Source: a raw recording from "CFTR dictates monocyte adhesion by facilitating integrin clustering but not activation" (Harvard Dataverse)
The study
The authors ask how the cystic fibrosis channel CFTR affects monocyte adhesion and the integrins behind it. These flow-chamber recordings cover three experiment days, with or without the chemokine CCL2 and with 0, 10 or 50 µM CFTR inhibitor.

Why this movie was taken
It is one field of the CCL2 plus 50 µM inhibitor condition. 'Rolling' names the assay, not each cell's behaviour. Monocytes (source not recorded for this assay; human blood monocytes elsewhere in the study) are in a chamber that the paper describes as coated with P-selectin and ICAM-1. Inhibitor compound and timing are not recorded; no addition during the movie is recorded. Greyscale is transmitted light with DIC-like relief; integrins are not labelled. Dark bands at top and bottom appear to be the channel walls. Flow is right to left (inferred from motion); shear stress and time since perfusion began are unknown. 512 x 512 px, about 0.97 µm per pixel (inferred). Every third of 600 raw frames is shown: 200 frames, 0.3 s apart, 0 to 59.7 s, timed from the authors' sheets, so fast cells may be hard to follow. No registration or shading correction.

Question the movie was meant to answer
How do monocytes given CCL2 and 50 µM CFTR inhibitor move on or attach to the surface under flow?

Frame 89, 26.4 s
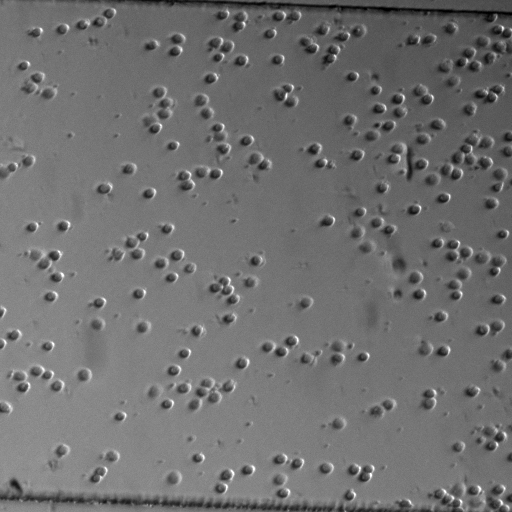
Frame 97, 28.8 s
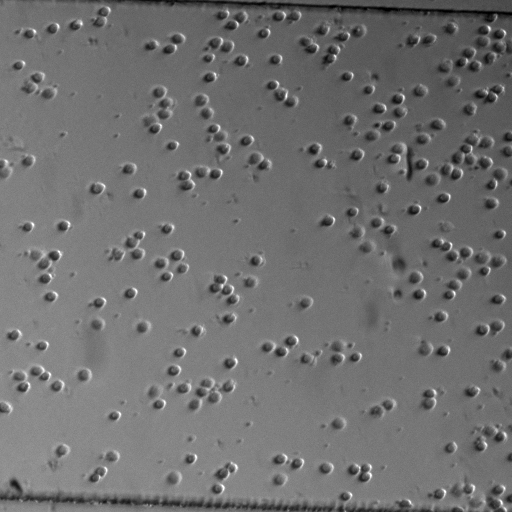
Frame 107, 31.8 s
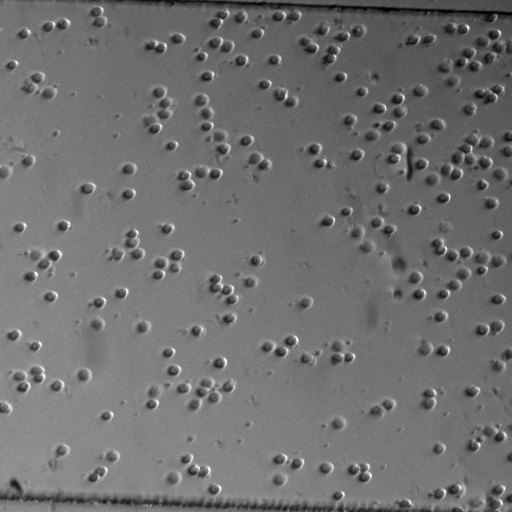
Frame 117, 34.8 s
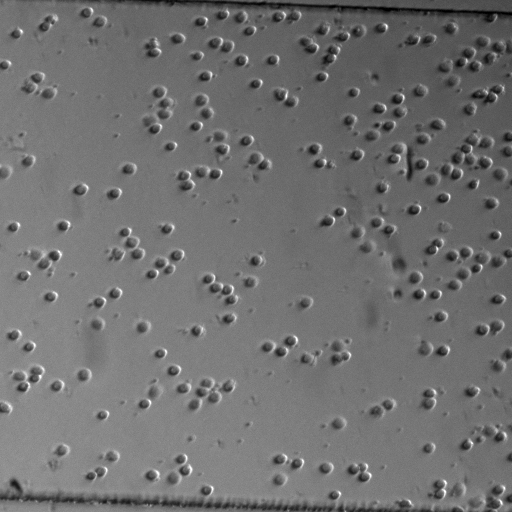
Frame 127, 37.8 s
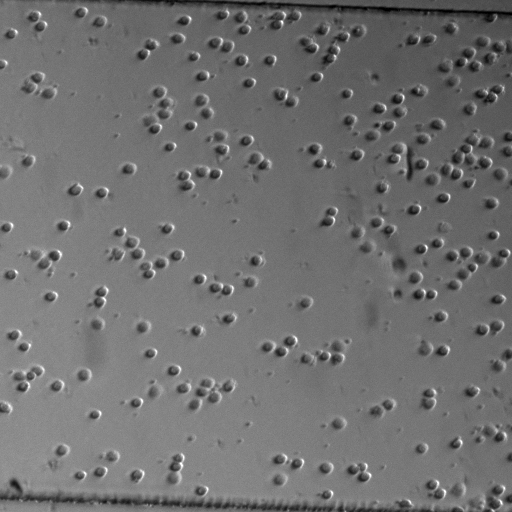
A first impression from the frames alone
The same roller glides past one anchored cell but bursts past the next, and contact offset differs. This cell rolls at about 3 µm/s, touches the first fixed cell with its centre about 10 µm to one side and passes with no jump. About 10 s later it meets a second fixed cell almost head-on, offset by only about 3-4 µm, and appears just downstream of it after a rapid move. The small sharp cell also bursts past a nearly in-line pale cell near 12.9 s, then slides slowly past the next one on a larger offset. This suggests that geometry, not only chance bond failure, decides between gliding and bursting: a head-on roller must climb or swing, which could lift its bonds off the floor and expose it to faster flow. The notes describe both outcomes but not this possible rule. It rests on very few encounters.

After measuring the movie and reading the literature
Head-on rollers jump past stuck cells
In 16 to 20 of 26 tracked passages, a rolling white blood cell that met a stuck cell within 3 micrometres of head-on lurched past it in a sudden jump, against about one in five when it passed a cell's width to the side; many head-on contacts could not be followed to the end.

What cannot be settled comes first. Of 96 clean contacts within 3 px of head-on, only 26 were followed to completion, so the rates below describe completed passages. Height, bonds and shear were not measured and no model was run, so the mechanism is untested.

The event itself is real. The roller passes the first stuck monocyte 9-11 px to the side without a jump. It meets the second about 5 px off centre, is held nine frames while its image brightens, then moves 13.3 px in one 0.3 s frame, about 43 um/s against 2.7 um/s while rolling. The small sharp cell repeats the contrast: a burst at 3.6 px offset, a slide at 9.3 px. The focal roller also jumps once in the open, so bursts need no obstacle.

I tracked six movies and scored completed encounters free of third cells. Bursts (at least 6 px in 0.3 s) occurred in 20/26 passages at 0-3 px offset, 13/32 at 3-6, 11/38 at 6-9 and 24/104 at 9-14; isolated rollers burst in 14% of similar paths. A test for identity swaps removed 7 of 33 in-line bursts but only 1 of 24 at 9-14 px, so swaps inflated the first figures; 16/22, 10/29, 11/38 and 23/103 remain, and the trend holds (rho -0.29, n=192) and at thresholds of 4-10 px. The excess is clear only under 3 px. The focal cell's own bin, 3-6 px, is not clearly separated, and the main movie alone is not significant (p=0.15). The trend appears in four of five other movies, one weakly, and reverses in the fifth. It is present in the one movie without drug or chemokine and the one with chemokine only.

Offset is not a strict rule: 25 of 58 passages under 6 px were gentle. What separates them is route. On reaching 10 px upstream, cells that later burst lie 4.1 px to the side and gliders 5.7; two frames later, 4.2 against 6.5. The reader grouped climbing and swinging as causes of bursts; here swinging aside goes with gliding and staying in line with bursting. Slowing before the crest and the focal cell's brightening fit riding up on the anchored cell. Release of stretched tethers would fit too, and tether breaks do give forward jumps (PMC4928115).

The nearest paper opened, PMC3281875, shows that relative cell position changes local shear. What is left as new is the offset-and-route link. The source paper was unavailable, and classic collision papers recalled from memory were not reachable. One day, one frame in three, and a mechanically unsurprising result.

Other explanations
1. Chance bond or tether failure alone. FOR: isolated rollers burst in 14% of equal paths; the focal cell also jumps alone. AGAINST: 16/22 at <3 px vs 23/103 at 9-14 px. As sole cause about 8%; it is the background rate.
2. Tracker swaps or selective track loss. FOR: 7 of 33 in-line bursts fail the swap test against 1 of 24 at 9-14 px, and 74 near-in-line tracks are lost. AGAINST: trend unchanged after removal (rho -0.29); about 13 of 16 drawn in-line bursts look genuine by eye (unblinded, my judgement); some lost tracks are unlinked jumps. About 12%.
3. Stored load: the roller is held by cell-cell adhesion or against the bump, stretches tethers, then releases. FOR: slowing before the jump; tether breaks give forward micro-jumps (PMC4928115). AGAINST: nothing here separates it from lifting. About 35%; may act together with climbing.
4. Hits by free-flowing cells. FOR: streaking cells at a few larger-offset bursts. AGAINST: not seen in most in-line bursts. About 5%.
5. Drug or chemokine effect. AGAINST: trend present in one movie without either and one with CCL2 only. About 2%.

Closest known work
Nearest opened: PMC3281875 (passages). Side-view micro-PIV and CFD of a tumour cell approaching, colliding with and detaching from an adherent neutrophil. Same: relative cell-cell position changes local shear. Differs: static position states, about arrest; no lateral offset against rolling jumps in the passages read.
PMC4928115 (opened, passages): neutrophils on P-selectin make forward micro-jumps when tethers break. Same: sudden jumps while rolling. Differs: no adherent obstacle in the passages read.
PMC13685610 (opened, passages): same group's later actin-cortex paper; nothing on collisions in the passages read.
PMC7928530 (not opened): simulated tumour-cell adhesion in a network; abstract has neither offset nor passing.
LEFT AS NEW: only the measured link between lateral offset (and swinging aside) and a burst when a rolling cell passes an anchored one.
Recalled, not found by search: King and Hammer on hydrodynamic interactions between rolling leukocytes; Kadash and colleagues on neutrophil collisions and strings. Either could contain this.

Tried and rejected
First script failed (missing module). First encounter table mixed in crowded clusters, giving 28% bursts even at 20-30 px; replaced by encounters with no third cell within 13 px. Stricter gaps leave few cases: 16 px 13/15 at 0-3 px vs 13/54 at 9-14; 20 px 4/5 vs 5/30. |dy| at crossing dropped as circular; lateral shift before the burst was biased because gliders have more frames, so it was repeated time-matched. Loss as an outcome could not be scored: lost tracks mix detachment, unlinked jumps and tracking failure. Some 'anchored cells' are marks or debris.
RAW DATA: no frame-to-frame sign of splices or repeats in the main movie; it is a transmitted-light movie, not a projection. Only every third raw frame is kept, so a 'jump' could be several quick steps within 0.3 s; sampling is the same at every offset, so it should not make the trend. Overlap of cells in the image could, and was tested. The other movies were not checked for splices.

